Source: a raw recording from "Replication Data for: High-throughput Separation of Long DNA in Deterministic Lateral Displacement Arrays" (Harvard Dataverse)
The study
The authors drive stained, purified DNA by pressure through PDMS micropillar arrays (deterministic lateral displacement) and test how DNA length, concentration and flow speed affect its sideways position. There are no cells or enzymes; transport is passive.

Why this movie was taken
It is one of many recordings, each at one pressure, made to compare inlet and outlet positions across pressures and three lambda concentrations. Here lambda DNA (48.5 kbp, 230 µg/mL) is mixed with a 0.25-10 kbp ladder (100 µg/mL) at 3000 mbar, about 20 mm/s in the gaps. The sample enters along one side, beside DNA-free buffer. Two unregistered widefield panels show the same outlet region simultaneously: left lambda (YOYO-1), right ladder (YOYO-3); sides and dyes are inferred and bleed-through is uncorrected. Pillars are unstained (pitch about 18 µm, gaps 2.8 µm). Flow is right to left (inferred). 10x, 1.6 µm/pixel; 220 consecutive frames, 51.7 ms apart, 50 ms exposure, 4.29-15.63 s of a 20 s recording; flow start unknown. Single molecules are motion-blurred and apparent pattern motion can be aliased. Contrast is fixed separately per panel, so panel brightness is not comparable.

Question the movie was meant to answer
How are the long and short DNA distributed across the array width at the outlet under these conditions, and does this change with time?

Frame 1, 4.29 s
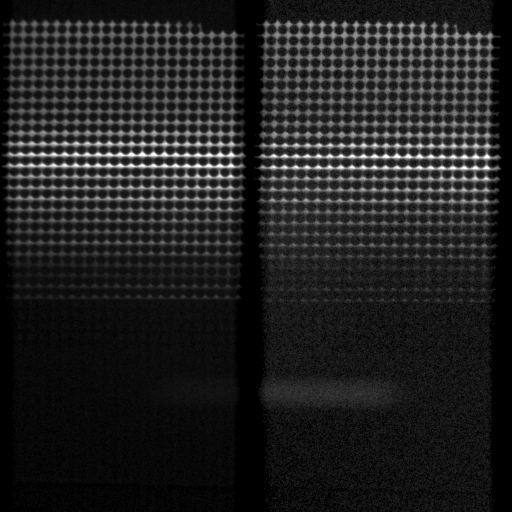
This system is purified, stained DNA carried by pressure through a tilted micropillar array, with nothing active or living in it. Long lambda molecules (48.5 kbp) and short ladder fragments (0.25-10 kbp) share the stream. In deterministic lateral displacement, objects above a critical size are bumped sideways at successive pillars, while smaller ones stay with the local flow. DNA complicates this because its coils deform: at about 20 mm/s through 2.8 µm gaps, shear should stretch lambda faster than it can relax. From other work, lambda starts to overlap near 100 µg/mL (400 µg/mL is about four times overlap, PMC10893274), so at 230 µg/mL the molecules probably interact, and lambda could drag ladder along. The movie tests where each population exits and whether that holds over time.

Already, DNA of both populations is spread across much of the array. Both signals peak in the same few mid-array lanes and fade toward one edge, with a slight rise in the last lanes. Toward the other, DNA-rich edge both stay moderate, but ladder rises there while lambda stays level, so relative to its crest ladder is up to nearly twice as strong as lambda. Near the peak, DNA fills the spaces between pillars asymmetrically, as scalloped streams; nearer the DNA-rich edge it fills them more evenly. The matching peaks suggest poor separation by length, with some short DNA probably left nearer that edge. Without the inlet profile, one frame cannot show how far either population was displaced.

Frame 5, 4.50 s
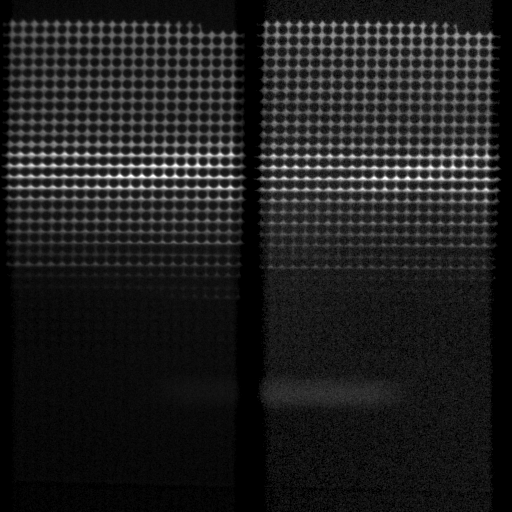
The lateral DNA distribution is unsteady, changing within about 50 ms while the lanes near the first edge stay almost constant. The DNA-rich crest moves roughly one or two lanes toward the DNA-poor side. Meanwhile the weak outer tail, including the slight rise in its last lanes, pulls in by about three lanes over roughly 0.15 s, leaving a fairly sharp boundary. By 4.50 s faint DNA is reappearing beyond that boundary, mainly at the presumed upstream end. This fits a new portion of sample being carried in from there, though the exposure blurs it.

Lambda and ladder change together, so short fragments probably follow the same collective flow, with bleed-through still a caveat. Diffusion is too slow to shift DNA across whole lanes this fast. Stretched, overlapping lambda probably makes the fluid elastic, and elastic stresses could make its streams fluctuate sideways. Variations in the inlet stream or the pressure could do the same, and this outlet view cannot separate them.

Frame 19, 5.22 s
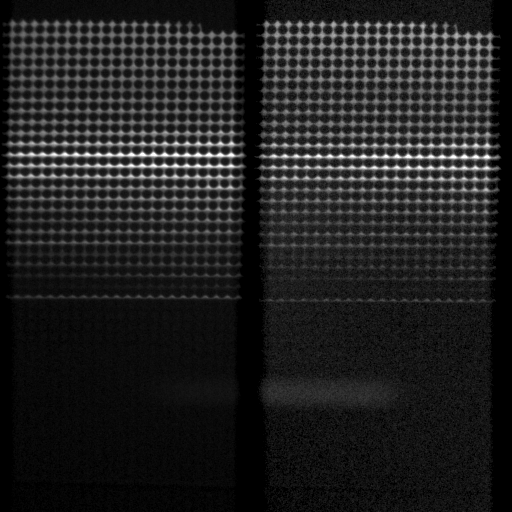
The DNA streams keep rearranging instead of settling. The crest holds four or so strong lanes at first, spreads into more, weaker lanes at about 4.76 s, then gathers again. By 5.22 s it peaks about one or two lanes back toward the DNA-rich edge. The outer tail moves the other way: it reaches one lane farther still, faintly, at 5.01-5.07 s, and by 5.22 s its clear limit lies some three lanes beyond the 4.50 s limit, ending in one DNA-rich lane beyond a nearly empty one. Such lanes came and went, so this is a fluctuation, not steady advance.

Because crest and tail move oppositely while lanes near the first edge barely change, the stream is not simply shifting as a block. That weakens a uniform pressure change as the cause and favours local sideways exchange upstream, probably driven by elastic stress in entangled, stretched lambda; an uneven inlet stream remains possible. The crest is always somewhat brighter toward the presumed upstream end, so only the modest excess in some of its outer lanes at 5.22 s hints at another parcel arriving. Ladder mirrors lambda throughout, so there is still no clear length separation, with bleed-through unresolved.

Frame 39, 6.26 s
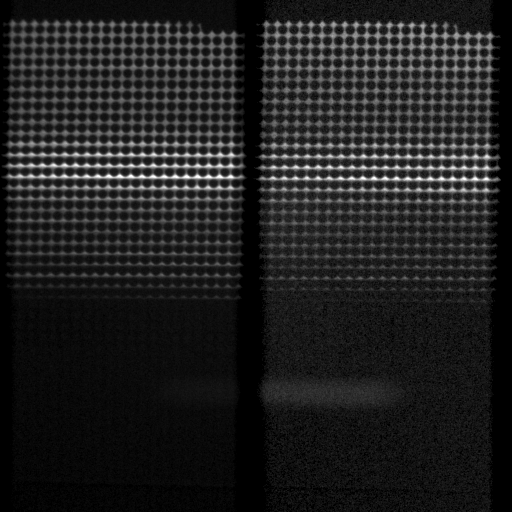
The DNA streams keep fluctuating around much the same lateral distribution. The crest stays near its earlier lanes, spreads toward the DNA-rich edge around 5.74-5.90 s and weakens, then tightens again and by 6.26 s peaks one or two lanes nearer the DNA-poor side. The outer tail first thins inside its limit, leaving that outermost lane standing apart at 5.38 s, then retreats two lanes by 5.58 s. It refills out to its earlier limit at 5.74 s and draws back at 5.90 s. At 6.00-6.05 s it reaches one lane beyond the lane that stood isolated at 5.22 s, so that lane is no fixed barrier. It then pulls in again and is partly recovering at 6.26 s.

At about 20 mm/s in the gaps, fluid should cross these roughly 20 pillars in tens of milliseconds. Rearrangements lasting several tenths of a second therefore span many replacements of the local DNA, so their source is probably slower and upstream: elastic instability of entangled lambda, or an unsteady inlet stream. Lanes near the DNA-rich edge still barely change, and ladder again mirrors lambda, so no length separation emerges, subject to bleed-through.

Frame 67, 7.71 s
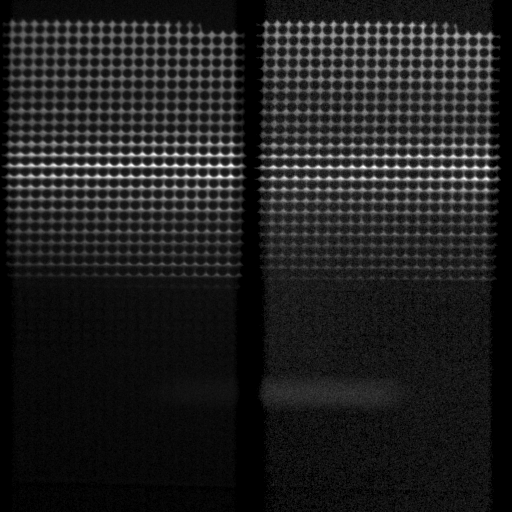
The DNA streams go on fluctuating about the same average layout, with no sign of settling. The crest swings one or two lanes toward the DNA-rich edge by 6.72 s, stays there until about 7.45 s, then partly returns, so at 7.71 s it peaks about one lane from where it did at 6.26 s. Meanwhile its outer flank fills and the tail beyond thins, leaves one lane isolated at 6.52 s, extends weakly at 7.45 s, then retreats about two lanes to a sharp edge.

The isolated lane runs unbroken past all the visible pillars between poorer neighbours, so DNA changes lanes little within this view and arrives already patterned. That is expected here: with pillar rows shifted by 1/50, even a molecule following the flow crosses a lane only about once in 50 pillars, and only about 20 are visible. At 7.45 s the inner crest lanes are slightly richer at the presumed upstream end than their usual gradient, weak support for parcels being delivered from there. Elastic instability of entangled lambda or an unsteady inlet both still fit. Ladder follows lambda in each swing, so length still gives no clear separation, bleed-through aside.

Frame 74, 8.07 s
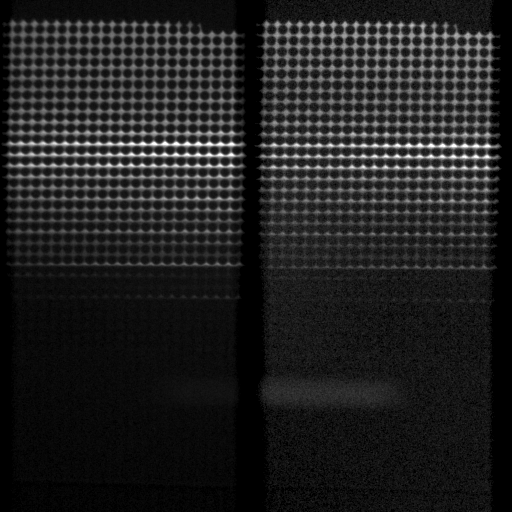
The DNA streams make another swing toward the DNA-rich edge, still without settling. By 8.07 s the lambda crest peaks one or two lanes nearer that edge than at 7.71 s and is richest at the presumed upstream end, so the newest portion is probably arriving displaced.

The tail changes faster. Its outer lanes thin by 7.91 s, leaving a sharp limit about three lanes farther in at 7.97 s, then refill to the former limit by 8.02 s. At 8.07 s DNA concentrates in one lane just inside that limit, while a faint new lane appears beyond a nearly empty one and weakens downstream. With transit comparable to the exposure, that gradient fits a stream that began arriving mid-exposure rather than DNA leaking across from neighbouring lanes.

Refilling within about 50 ms shows that the local pattern can follow upstream supply almost at once. It does not distinguish elastic instability from an unsteady inlet. Ladder shows the same crest shift and even the faint lane, so no length separation appears, bleed-through aside.

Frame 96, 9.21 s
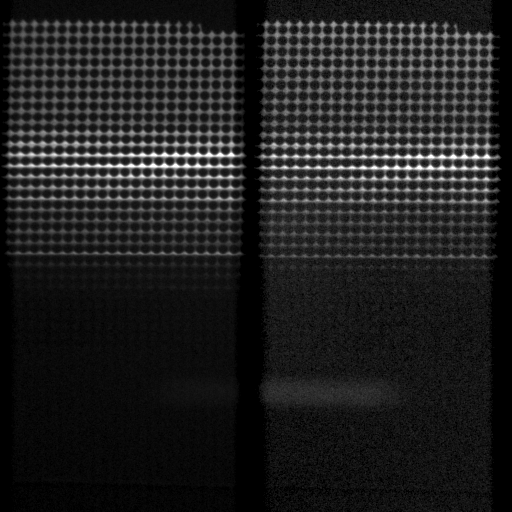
The DNA streams swing back without settling. The lambda crest has moved about one lane toward the DNA-poor side by 8.64 s, spreads and weakens around 8.95-9.05 s, then regathers in nearly the same lanes by 9.21 s.

The tail fluctuates independently and faster. It extends faintly at 8.28 s, thins at 8.43 s, reaches two lanes farther out at 8.74 s, draws back by 8.90 s and refills by 9.00 s, when DNA also drops abruptly just outside the crest's flank. By 9.21 s the tail ends in one rich lane, about one lane farther in than at 8.07 s, with only faint DNA beyond.

A rich lane beside a sharp drop keeps recurring in different lanes, which argues against a clogged or defective pillar row pinning it. DNA is probably gathered along a moving boundary upstream, by elastic flow of entangled lambda or an unsteady inlet. Ladder shares the crest shift and the limiting lane, so length still gives no clear separation, bleed-through aside.

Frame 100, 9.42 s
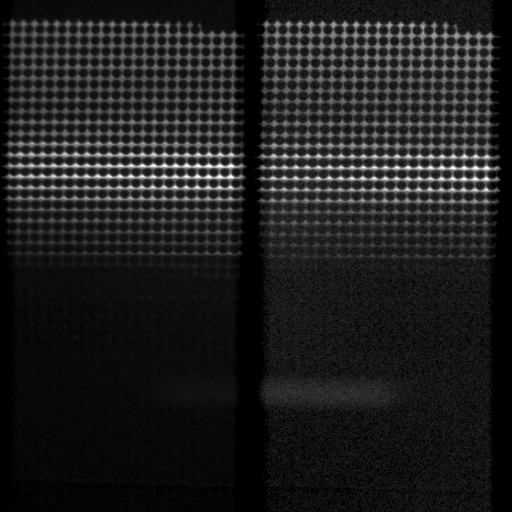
The DNA streams drift about one lane toward the DNA-poor side. DNA spreads into the crest's outer lanes from 9.26 s, and by 9.31 s the peak lies about one lane farther out than the middle of the earlier swing. At 9.42 s the lane on the crest's inner side is markedly poorer at the presumed upstream end, so DNA is being withdrawn from that side first where new sample enters, and the drift may continue.

The tail's rich limiting lane nearly empties within about 50 ms, leaving the clear limit about two lanes farther in. It then steps back out, reaching the same lane by 9.42 s but with less DNA. Because the limit stopped elsewhere in between, that lane is probably not a fixed barrier. The abrupt drop outside the crest has softened into a taper, so the boundary upstream has probably blurred or moved.

Ladder follows both changes, so length still gives no clear separation, bleed-through aside; elastic flow or an unsteady inlet remain possible.

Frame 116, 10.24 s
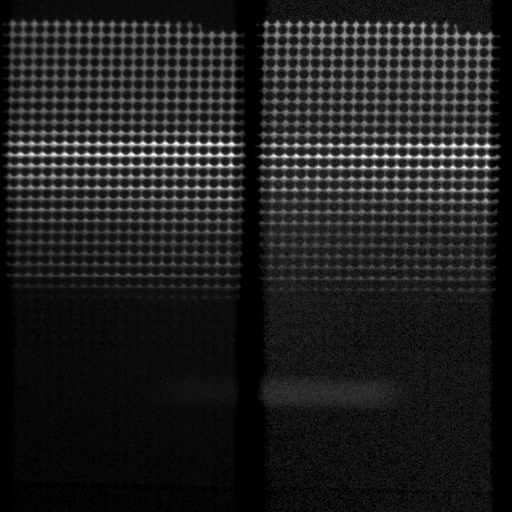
The DNA distribution widens as crest and tail separate. The crest's outward drift continues only briefly: DNA fills its outer lanes at 9.57 s. The crest then weakens and spreads at 10.09 s and regathers by 10.24 s one to two lanes nearer the DNA-rich edge. The tail's clear limit instead ends two to three lanes farther out.

The tail gets there unevenly. At 9.57 s an outlying lane is richest downstream, while fainter DNA enters upstream about two lanes farther out. By 9.68 s that outer lane runs past all the visible pillars, beyond several nearly empty ones. Some of those lanes refill by 9.83 s. This sequence fits a DNA-rich stream whose entry point moves sideways upstream, rather than DNA leaking from lane to lane here.

Opposite crest and tail movements again argue against a uniform shift. From other work, concentrated DNA in pillar arrays can form elastic waves; that is probable here, but an unsteady inlet remains possible. Ladder copies even the isolated lane, so length still gives no clear separation, bleed-through aside.

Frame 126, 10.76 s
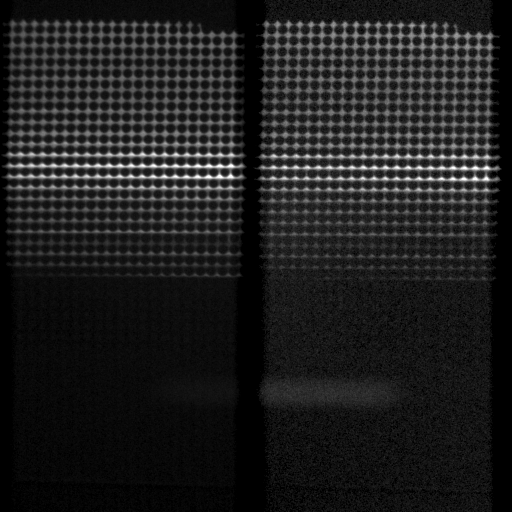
The lateral spread of DNA narrows again as crest and tail converge, reversing the widening seen at 10.24 s. The crest's core holds nearly still until 10.50 s, while its outer flank gains DNA at the presumed upstream end at 10.35 s and then thins. The core then steps outward, and by 10.76 s it peaks about one to two lanes nearer the DNA-poor side, with its outer lane richest upstream. The tail's clear limit retreats stepwise, about two lanes by 10.66 s, and at 10.76 s one lane outside it is refilling from upstream.

Within the tail, richer and poorer lanes alternate at 10.35 s and again, in part, at 10.76 s. DNA therefore probably arrives as several thin streams rather than one smooth gradient, consistent with sample and buffer being repeatedly folded together upstream. Elastic waves in entangled lambda could do this, but an unsteady inlet is not excluded. Lanes near the DNA-rich edge barely change.

Ladder copies the crest shift and the half-filled outer lane, so there is still no clear length separation, bleed-through aside.

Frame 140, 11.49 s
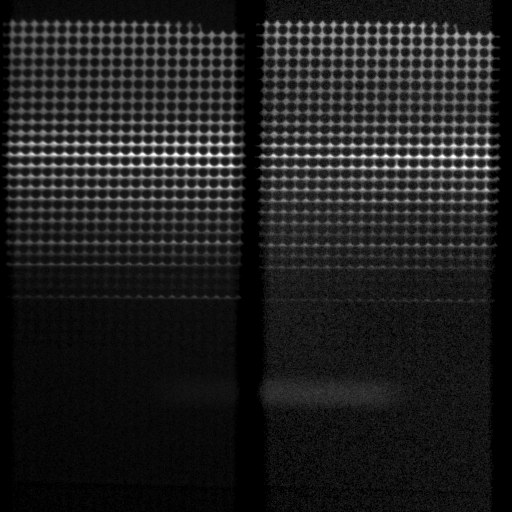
The DNA distribution widens again, after the crest first completes its outward swing. The outer lane that was filling from the presumed upstream end is full along its length by 10.87 s, supporting the reading that DNA arrives there rather than leaking in from neighbouring lanes. The lanes just inside it thin at the same time, so it briefly stands alone.

The crest meanwhile moves about another lane outward and stays there until 11.18 s. By 11.02 s the outer lane has nearly emptied and the crest has weakened and spread; both are recovering by 11.13 s. The crest then turns back: its inner flank gains DNA from the upstream end at 11.38 s, and by 11.49 s the peak lies about one lane nearer the DNA-rich edge than at 10.76 s. The tail's outer limit jumps about two lanes outward after 11.38 s, to a thin stream beyond nearly empty lanes.

This separation of crest and tail probably reflects sample being stretched and folded upstream, by elastic waves or an unsteady inlet. Ladder copies it all, so no length separation appears, bleed-through aside.

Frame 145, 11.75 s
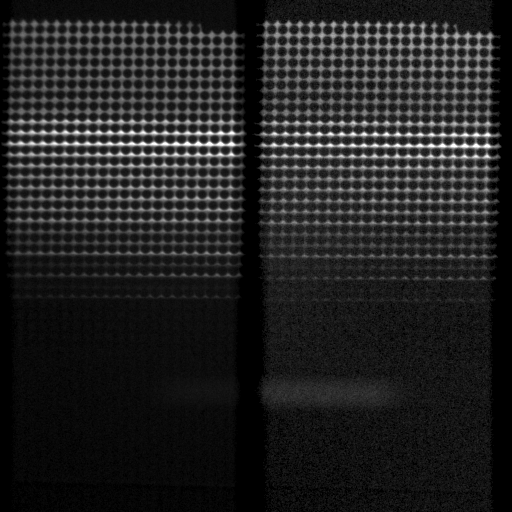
The DNA distribution keeps widening: the crest moves another one to two lanes toward the DNA-rich edge, continuing the shift seen at 11.49 s, while lanes on its outer flank gain DNA. The crest moves mostly by 11.64 s, blurs slightly, then regathers at 11.75 s.

The tail changes more abruptly. Its isolated outer stream fades and is gone by 11.59 s, while lanes just inside it refill, leaving a clear limit about two lanes farther in. At 11.69 s DNA re-enters the vacated lane, strongest upstream, and by 11.75 s it runs faintly past all the visible pillars, with a richer lane two lanes inside it. This again fits separate thin streams delivered from upstream rather than sideways leakage here.

Such splitting suggests continued folding of sample and buffer, probably by elastic waves in entangled lambda, though an unsteady inlet would also serve. Ladder mirrors the crest shift and the alternating tail lanes, so length still gives no clear separation, bleed-through aside.

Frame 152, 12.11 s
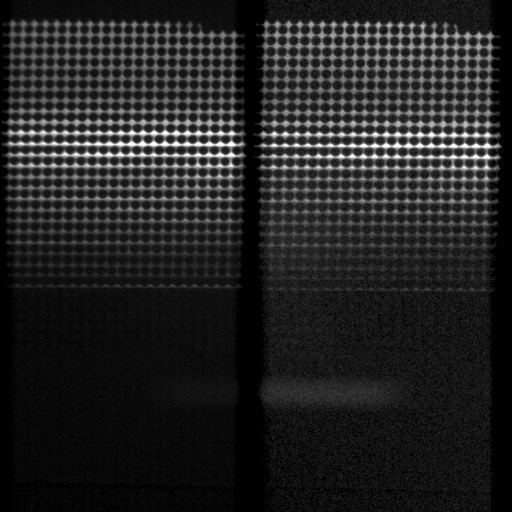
The crest settles at its position nearest the DNA-rich edge so far, and DNA gathers more strongly there. It weakens slightly at 11.85 s, then refills from the presumed upstream end. By 12.11 s its main lanes are unchanged but richer, and strong DNA extends about one lane nearer the DNA-poor side, while lanes between it and the tail have thinned.

The tail's faint outer stream vanishes within about 50 ms, and its clear limit has drawn in by 11.95 s. After 12.01 s the limit moves back out one lane per frame, ending as a thin stream beyond poorer lanes. Unless faster motion is being aliased, that is roughly 0.35 mm/s sideways, a few percent of the gap speed. This suggests that a boundary upstream sometimes sweeps gradually rather than only jumping, which a travelling elastic wave in entangled lambda or a drifting inlet stream could produce.

Ladder follows both the crest and the stepping limit, so there is still no clear length separation, bleed-through aside.

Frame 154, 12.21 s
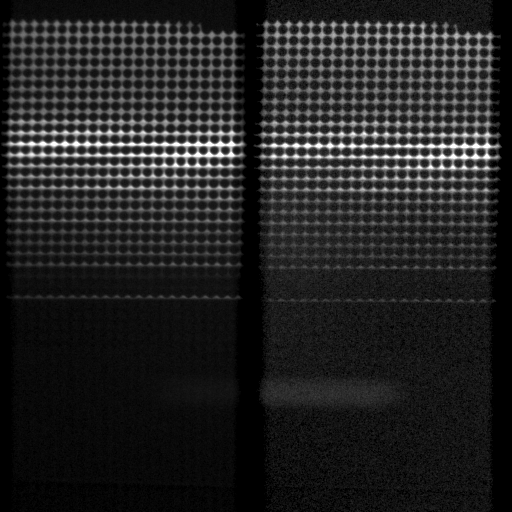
The tail splits: a thin DNA stream takes over the outermost lane while the bulk of the tail draws back. By 12.16 s faint DNA enters one lane beyond the 12.11 s limit, only in the presumed upstream half. By 12.21 s it runs past all the visible pillars, while the two lanes inside it have nearly emptied. The outward sweep continued for only one more lane, and its interior did not stay filled, so a simple travelling boundary is now less convincing. Upstream folding that cuts a strand of sample off from the tail fits better.

The crest's peak stays in the same lanes, but DNA gathers in its third strong lane toward the upstream end, so the crest broadens slightly toward the DNA-poor side there. The drop outside the crest moves out about two lanes, then back about three, so different parts of the stream are displaced independently. Elastic waves in entangled lambda could do this, as could an unsteady inlet. Ladder copies even the isolated strand, so there is still no length separation, bleed-through aside.

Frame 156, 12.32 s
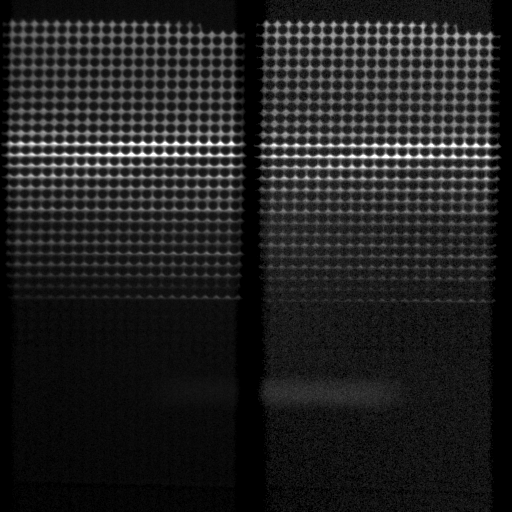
The split tail refills while an enriched patch passes down the crest. At 12.21 s the crest's third strong lane was richest toward the presumed upstream end. The rich stretch lies near mid-view at 12.26 s and in the downstream half at 12.32 s, about five pillars per frame or 1.6 mm/s. That is well below the flow itself, which replaces nearly the whole view between frames; DNA carried at that speed would be smeared across the view by the exposure, so aliasing is an unlikely explanation. A concentration wave in entangled lambda, or a slowly shifting boundary upstream, fits better than a parcel simply carried along. The crest's peak stays within about a lane, while DNA leaves its inner flank.

The tail's isolated strand fades by 12.26 s as DNA returns to the nearly empty lanes inside it, one of them richest upstream. By 12.32 s a filled taper reaches the same outer limit, so the split lasted only about 0.1 s. The drop outside the crest has moved out about two lanes. Ladder repeats these changes, so length still gives no clear separation, bleed-through aside; an unsteady inlet remains possible.

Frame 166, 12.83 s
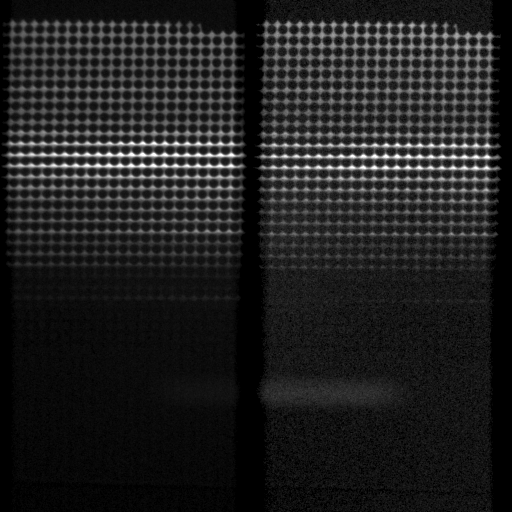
The tail splits again while the crest and the bulk of the tail converge. The crest weakens at 12.42 s as DNA spreads into its inner flank, then regathers, and by 12.83 s its peak lies about one lane nearer the DNA-poor side. The tail's clear limit draws in by two lanes at 12.47 s, steps out one at 12.57 s, then settles three lanes inside its 12.32 s position. At 12.73 s a faint strand enters four lanes beyond that limit, only in the presumed upstream half. By 12.83 s a strand runs past all the visible pillars one lane farther in, with nearly empty lanes between it and the tail.

A strand again enters from upstream across DNA-poor fluid, which supports folding there over leakage here, whether from elastic waves in entangled lambda or an unsteady inlet. A slow enriched patch also recurs in the same crest lane as at 12.21-12.32 s: from 12.68 to 12.83 s it moves from the upstream end past mid-view at roughly 1.3 mm/s. Two such passages make a real slow wave more likely, though still tentative.

Ladder shows the same crest and limit, and faintly the strand, so length still gives no clear separation, bleed-through aside.

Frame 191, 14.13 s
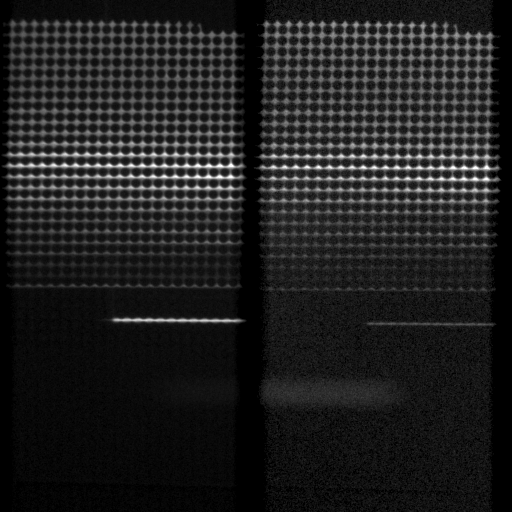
Two compact, DNA-rich objects, probably aggregates, pass along the same lane about 0.36 s apart, in nearly DNA-free fluid beyond the tail. The first enters at 13.77 s, its smear covering about three pillars, and crosses the rest of the view at 13.82 s. The second is caught at 14.13 s, its smear running from the presumed upstream end past about a dozen pillars and stopping mid-view at the same place in both signals, as if the exposure ended during its passage. A much fainter streak in that lane at 13.66 s ends mid-view and does not continue. Staying in one lane over 20 pillars does not by itself show bumping, since the row shift is only 1/50, but arriving twice in the same lane fits sorting to a set position.

In lambda each smear is nearly as bright as the crest, but in ladder it is much dimmer. Simple bleed-through should scale alike, so it explains at most about a quarter of the crest's ladder signal, strengthening the case for poor separation by length.

Otherwise the stream keeps fluctuating. The tail refills to the 12.83 s strand by 13.04 s, splits at 13.25 s, draws in three lanes by 13.92 s, then ends two lanes farther out beyond poorer lanes. The crest shifts about one lane toward the DNA-poor side, richest upstream on its outer flank.

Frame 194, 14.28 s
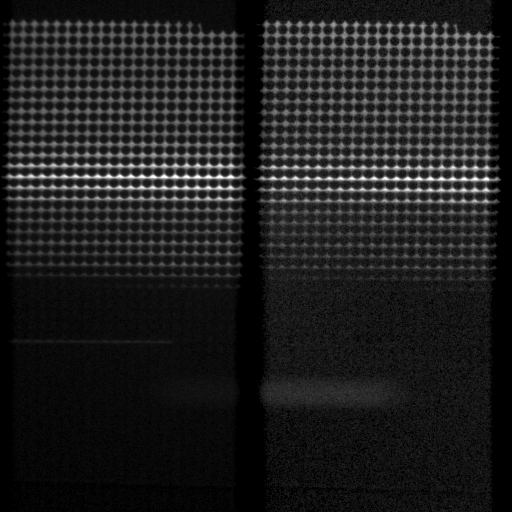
The aggregate seen at 14.13 s is carried out of view in its own lane: at 14.18 s its smear occupies the complementary downstream half. Its gap from the earlier smear is about one pillar pitch. This confirms the inferred flow direction and an exposure ending mid-passage. A second, much fainter object follows two lanes farther out, entering at 14.23 s and leaving by 14.28 s. Attributing both gaps to the roughly 1.7 ms between exposures gives about 10 and 25 mm/s, close to expected transport. Neither changes lane, but over about 20 pillars of an array with a 1/50 row shift most flow-following particles would not either, so this is only weak evidence for bumping.

Meanwhile the crest moves about one lane toward the DNA-poor side, which fits its upstream-rich outer flank at 14.13 s. The tail's limiting lane empties by 14.18 s, pulling the clear limit in three lanes. The tail then refills more evenly, and its former limiting lane is faintly returning from upstream at 14.28 s. Elastic folding or an unsteady inlet remain possible. Ladder copies the crest and tail, so no length separation emerges.

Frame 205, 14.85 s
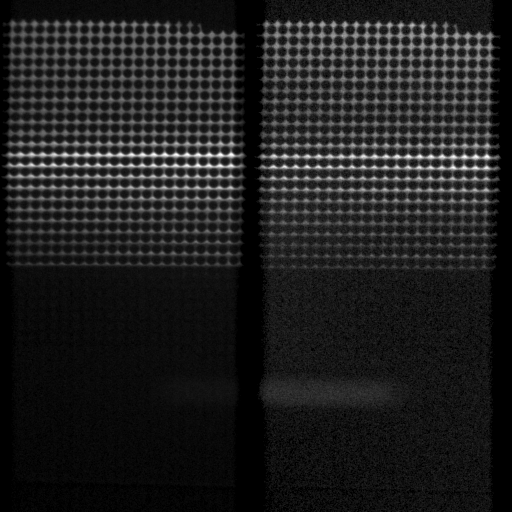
The DNA stream first moves outward at both ends, then its crest swings back toward the DNA-rich edge. The crest continues its outward drift to about 14.44 s, its farthest yet toward the DNA-poor side. In the same moments the tail throws out a strand: faint DNA enters two lanes beyond the 14.28 s limit at 14.39 s, only at the upstream end, and by 14.49 s it runs past all the visible pillars as a distinct strand while lanes inside it thin. It is gone by 14.54 s, so delivery to that lane lasted only about one exposure or two.

At 14.70 s the tail's limiting lane stands alone beyond depleted lanes. At 14.75 s it too has faded and DNA drops abruptly about three lanes inside the 14.28 s limit; by 14.85 s the tail has refilled to one lane short of that limit. Over those last 0.2 s the lambda crest moves one to two lanes toward the DNA-rich edge, and the former drop outside it fills into a gradual taper. Crest and tail thus moved together at first and separately afterwards, so neither drives the other here. Upstream folding, probably by elastic waves, still fits, although an unsteady inlet remains possible. Ladder copies the strand, crest shift and final limit, so length still gives no clear separation.

